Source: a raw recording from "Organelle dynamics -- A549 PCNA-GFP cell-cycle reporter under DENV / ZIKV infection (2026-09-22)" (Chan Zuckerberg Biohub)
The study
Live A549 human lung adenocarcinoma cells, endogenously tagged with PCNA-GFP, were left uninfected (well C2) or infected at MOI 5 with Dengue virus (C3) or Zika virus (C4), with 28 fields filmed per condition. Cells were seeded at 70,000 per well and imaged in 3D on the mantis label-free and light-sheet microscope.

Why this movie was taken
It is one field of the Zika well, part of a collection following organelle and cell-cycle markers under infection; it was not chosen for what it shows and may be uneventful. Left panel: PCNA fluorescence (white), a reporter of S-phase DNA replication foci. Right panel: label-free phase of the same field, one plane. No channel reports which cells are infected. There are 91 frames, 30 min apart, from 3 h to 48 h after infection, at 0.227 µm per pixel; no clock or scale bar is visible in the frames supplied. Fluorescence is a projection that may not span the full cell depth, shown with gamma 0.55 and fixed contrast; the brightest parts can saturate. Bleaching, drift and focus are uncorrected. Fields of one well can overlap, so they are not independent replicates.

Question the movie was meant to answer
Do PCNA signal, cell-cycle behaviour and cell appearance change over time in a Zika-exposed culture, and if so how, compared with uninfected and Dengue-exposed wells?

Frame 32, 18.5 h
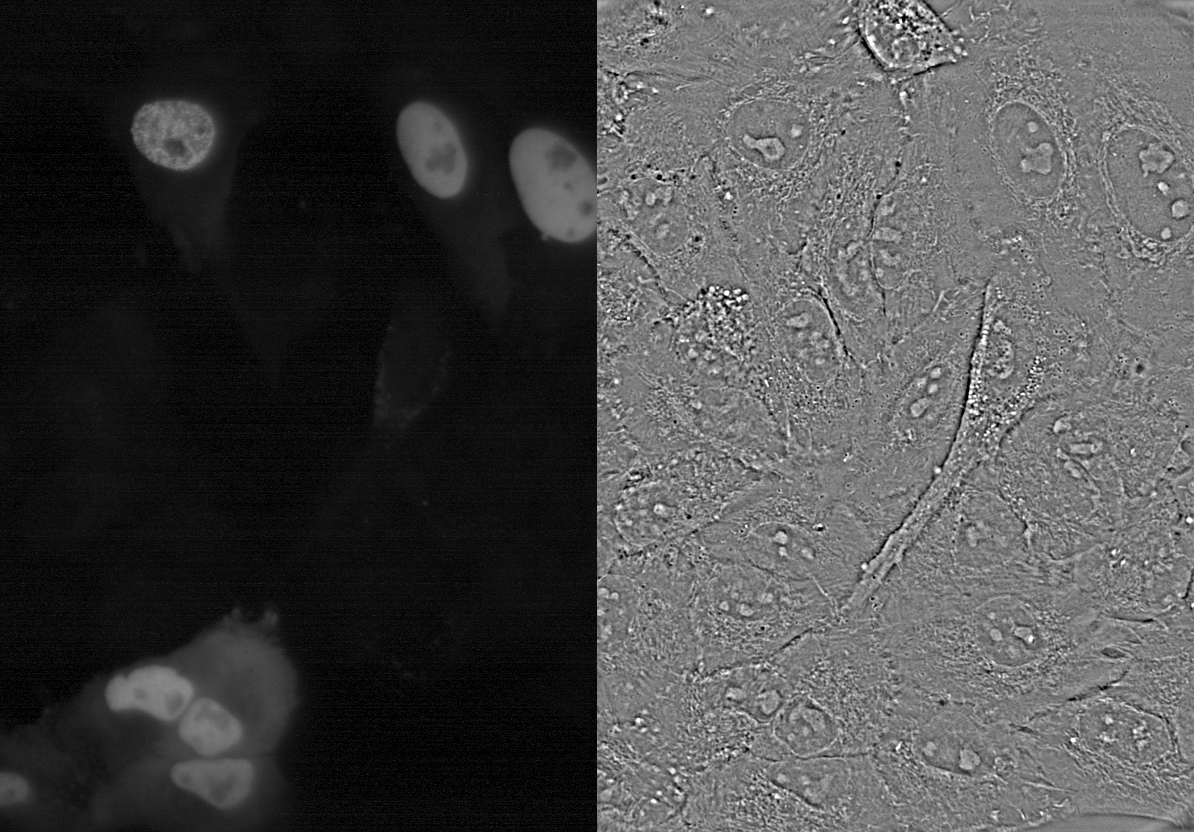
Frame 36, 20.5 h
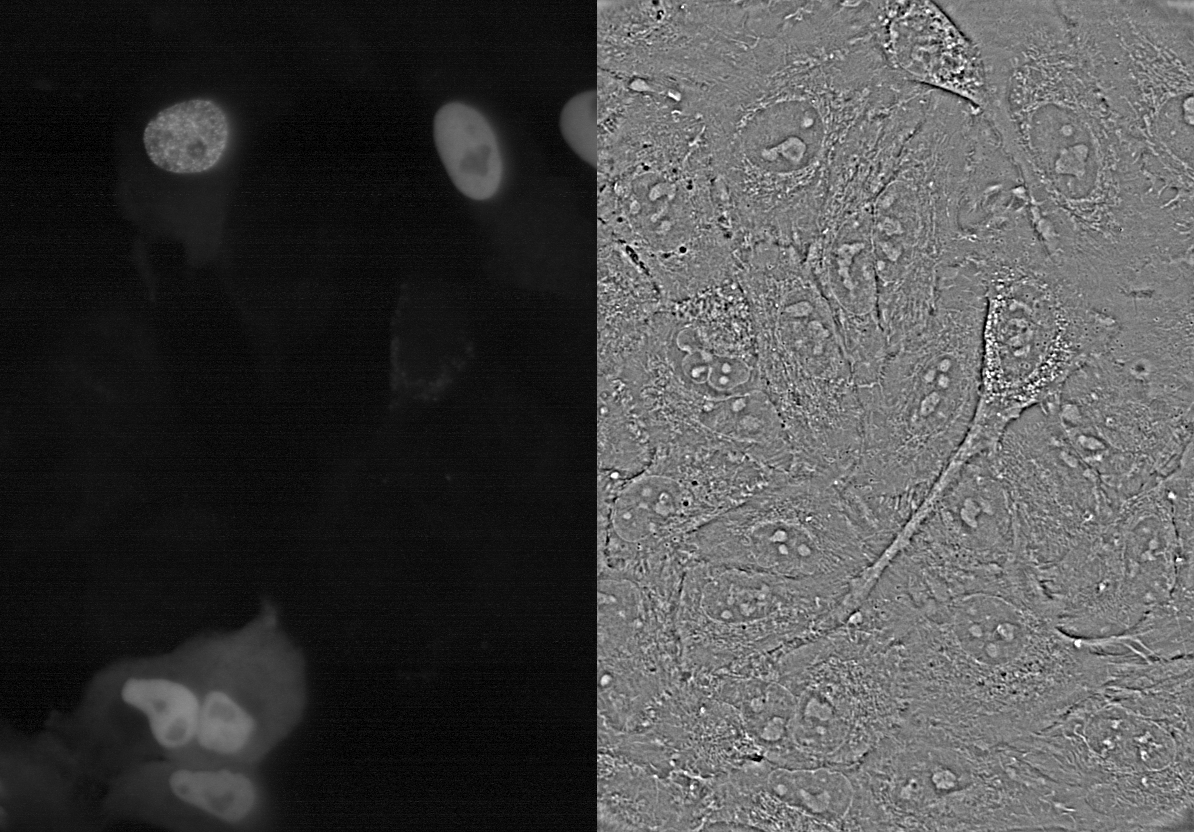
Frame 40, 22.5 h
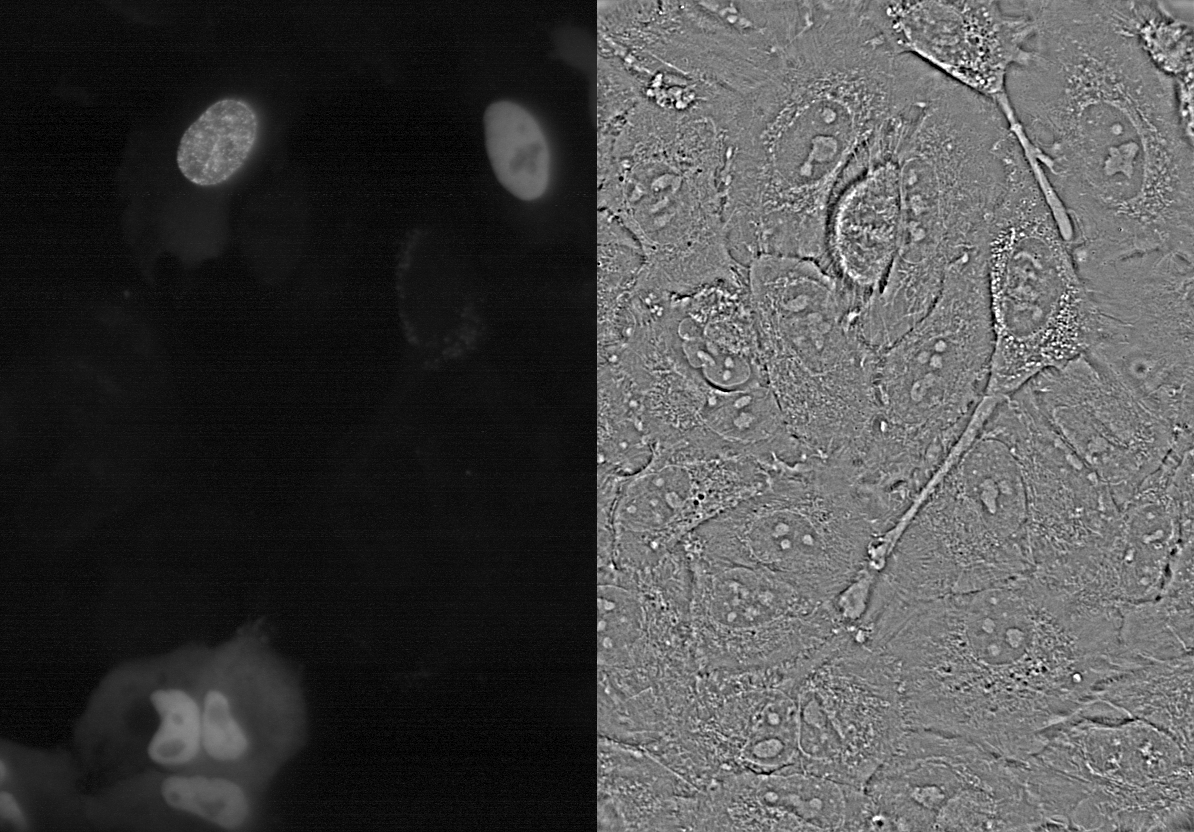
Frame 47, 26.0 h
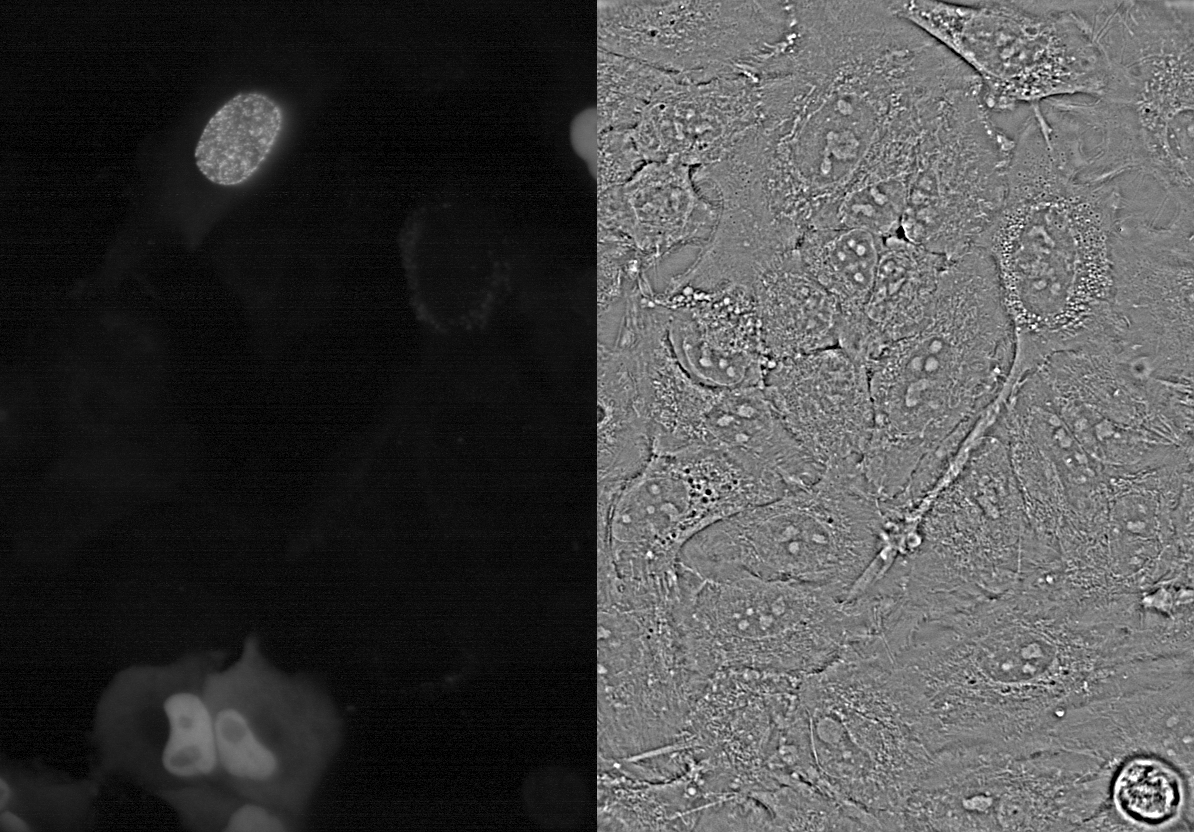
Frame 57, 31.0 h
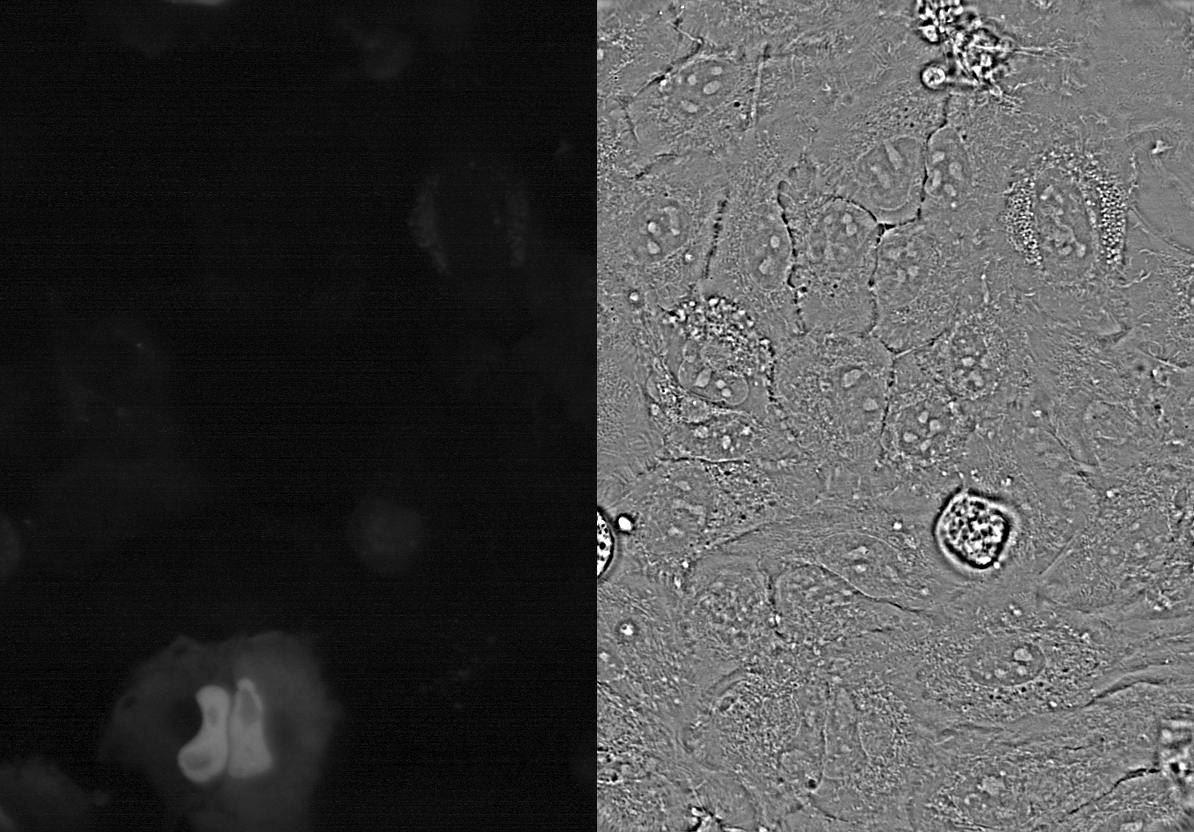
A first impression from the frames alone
Two unrelated focus-free nuclei bend away from rounded juxtanuclear zones and end up back to back. Seen: oval nuclei at 12 to 16 h become kidney-shaped. By 22.5 h the older nucleus curves around a rounded PCNA-poor zone. By 31 h both nuclei are flattened against the shared cell border and hollowed on their outer sides. The older cell fragments its nucleus by about 33 h. Established: flavivirus replication membranes gather beside the nucleus. Inference: a growing membrane compartment or organelle cluster may exclude soluble PCNA and indent each nucleus. The back-to-back arrangement could also be polarisation by cell-cell contact, an enlarged Golgi or centrosome region, or a vacuole. Bending before death in one cell and survival in the other make it worth testing as a marker of infection stage. Infection is unmarked.

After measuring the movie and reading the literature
Zika-well nuclei bend around a juxtanuclear zone
In a Zika-exposed culture, two neighbouring unrelated cells each show a nucleus that bends over hours around a granular patch poor in the fluorescent protein; this could be a known viral membrane compartment, but infection was not marked and automated counts did not separate infected from uninfected wells.

What cannot be shown comes first. No channel marks infection or any organelle, so whether the zones are viral, and whether they push the nucleus, is untested. The available test, comparing wells, came out against specificity: deep PCNA dip with concavity was detected in 16/69, 17/198 and 102/271 nuclear detections in three Zika fields, 30/171 and 28/269 in two uninfected fields and 33/146 in one Dengue field. Deep dips alone occurred in 48-79% of detections in every field. These detections repeat the same cells and include segmentation errors, so they neither prove nor exclude a modest effect.

The local event is real in 2 of 2 focal cells. They are not sisters: the right cell is born between frames 16 and 20 beside an existing left cell. Between 16.5 and 32.5 h the left nucleus goes from solidity 0.945 to 0.816, most of it by 22.5 h, and its concavity grows from 4% to 20% of nuclear area. The right nucleus follows, from 0.977 at 18.5 h to 0.876 at 30.5 h. PCNA on the hollow side falls by 50-59% in the left cell at 22.5-30.5 h and up to 44% in the right, but the left dip was undetected at 18.5 h and only 5% at 32.5 h along the chosen row. Phase shows fine granular material in the hollows. The left cell fragments by 33.5 h; the right one survives. The left nucleus was already irregular at 3 h, which weakens a purely viral account of its shape.

Projection cannot have produced the bending, which phase also shows, but local thinness could contribute to the PCNA dip.

One similar cell occurs in Zika field 0215, where a C-shaped nucleus surrounds a dark zone until 48 h. Field 0149 has many bent nuclei, unchecked in phase. Uninfected fields also have bent nuclei: lobed ones after division and one dented by a high-contrast inclusion, with a few unresolved candidates.

A viral juxtanuclear membrane compartment is the leading explanation at about 0.45, barely ahead of an ordinary organelle centre with contact-driven displacement at 0.35. The nearest paper opened, PMC13517270, describes a rounded Zika compartment beside the nucleus around the centrosome; PMC10754076 filmed ER clusters converging there. What may be new is only the time course of bending in two live cells. Back-to-back placement is a single pair. The finding is a sound observation and an unproven marker.

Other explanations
1. Ordinary centrosome-Golgi-ER region with contact-driven nuclear displacement, infection irrelevant (about 0.35). For: PCNA dips are common in all wells; nuclei lie flat on the shared border. Against, weakly: concavity grows over hours in both cells; the 0215 hollow does not face a touching nucleus in most frames.
2. Pre-existing or pre-death nuclear deformation (about 0.15). For: A was irregular from 3 h and died; uninfected 0090 has strongly lobed nuclei, most with foci but at least one concave nucleus apparently without. Against: B and the 0215 cell survive to the end.
3. Vacuole, engulfed debris or autophagic body (about 0.05). For: uninfected 0075 shows a nucleus dented by an inclusion body. Against: focal zones have fine low-contrast texture.
4. Projection: nuclear bending is visible in the independent phase plane, so shape is not produced by it. The PCNA dip could be partly or wholly local thinness or limited projection depth; the 3D stack was not available. Bleaching cannot make a within-frame ratio; saturation does not reach cytoplasm.
Back-to-back placement: n=1 pair, possibly chance plus contact.

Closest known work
Nearest opened: PMC13517270 (passages): Zika compartment, toroidal or spherical, beside the nucleus around the centrosome, with ER and Golgi. Same: position and rounded form. Differs: marked infection, stained cells; nuclear bending not in the passages returned. My first term search there returned no match although the text contains one of the terms, so absence is not established.
PMC10754076 (passages): live Zika ER clusters converging into a perinuclear compartment of 50-300 square micrometres; no match for deform, kidney, indent or concave.
PMC5915449 (passages): perinuclear Zika factories at the nuclear edge, lacking in Dengue, Vero cells.
PMC8435300 (passages): large viral factories and lost Golgi stacks in glioblastoma cells.
PMC8699624 (not opened, abstract): toroidal Zika viroplasm and microtubules.
PMC13288479 (not opened, abstract): one-sided Zika vesicle clusters and aggresomes in A549.
Left as possibly new: only the hour-by-hour course of nuclear bending and PCNA exclusion in two live cells, of unproven infection.

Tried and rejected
Automated concavity >0.06, by time bin: main Zika 0.05-0.12 up to frame 54, then 0.90 (9 of 10 detections, the merged focal pair), then 0.18; Zika 0215 0.08-0.19; Zika 0149 0.11-0.43; uninfected 0090 0.06-0.25; uninfected 0075 0.00-0.17; Dengue 0.09-0.29. Zika 0215 does not exceed uninfected.
Enclosed-basin detector: found focal A, B and the 0215 cell, but many hits were gaps between cells, and open zones were missed.
Radial dip >15%: 45-85% of nuclei in every well; not specific.
Deep dip >40% plus concavity, frames 31-91: Zika main 16/69, 0215 17/198, 0149 102/271; uninfected 0090 30/171, 0075 28/269; Dengue 33/146. These are repeated detections of the same cells, with merged nuclei, debris and mis-segmented cell bodies among them.
Automatic splitting of the focal pair failed after frame 34, hence hand markers. Not possible here: viral or organelle staining, 3D phase, replicate wells.

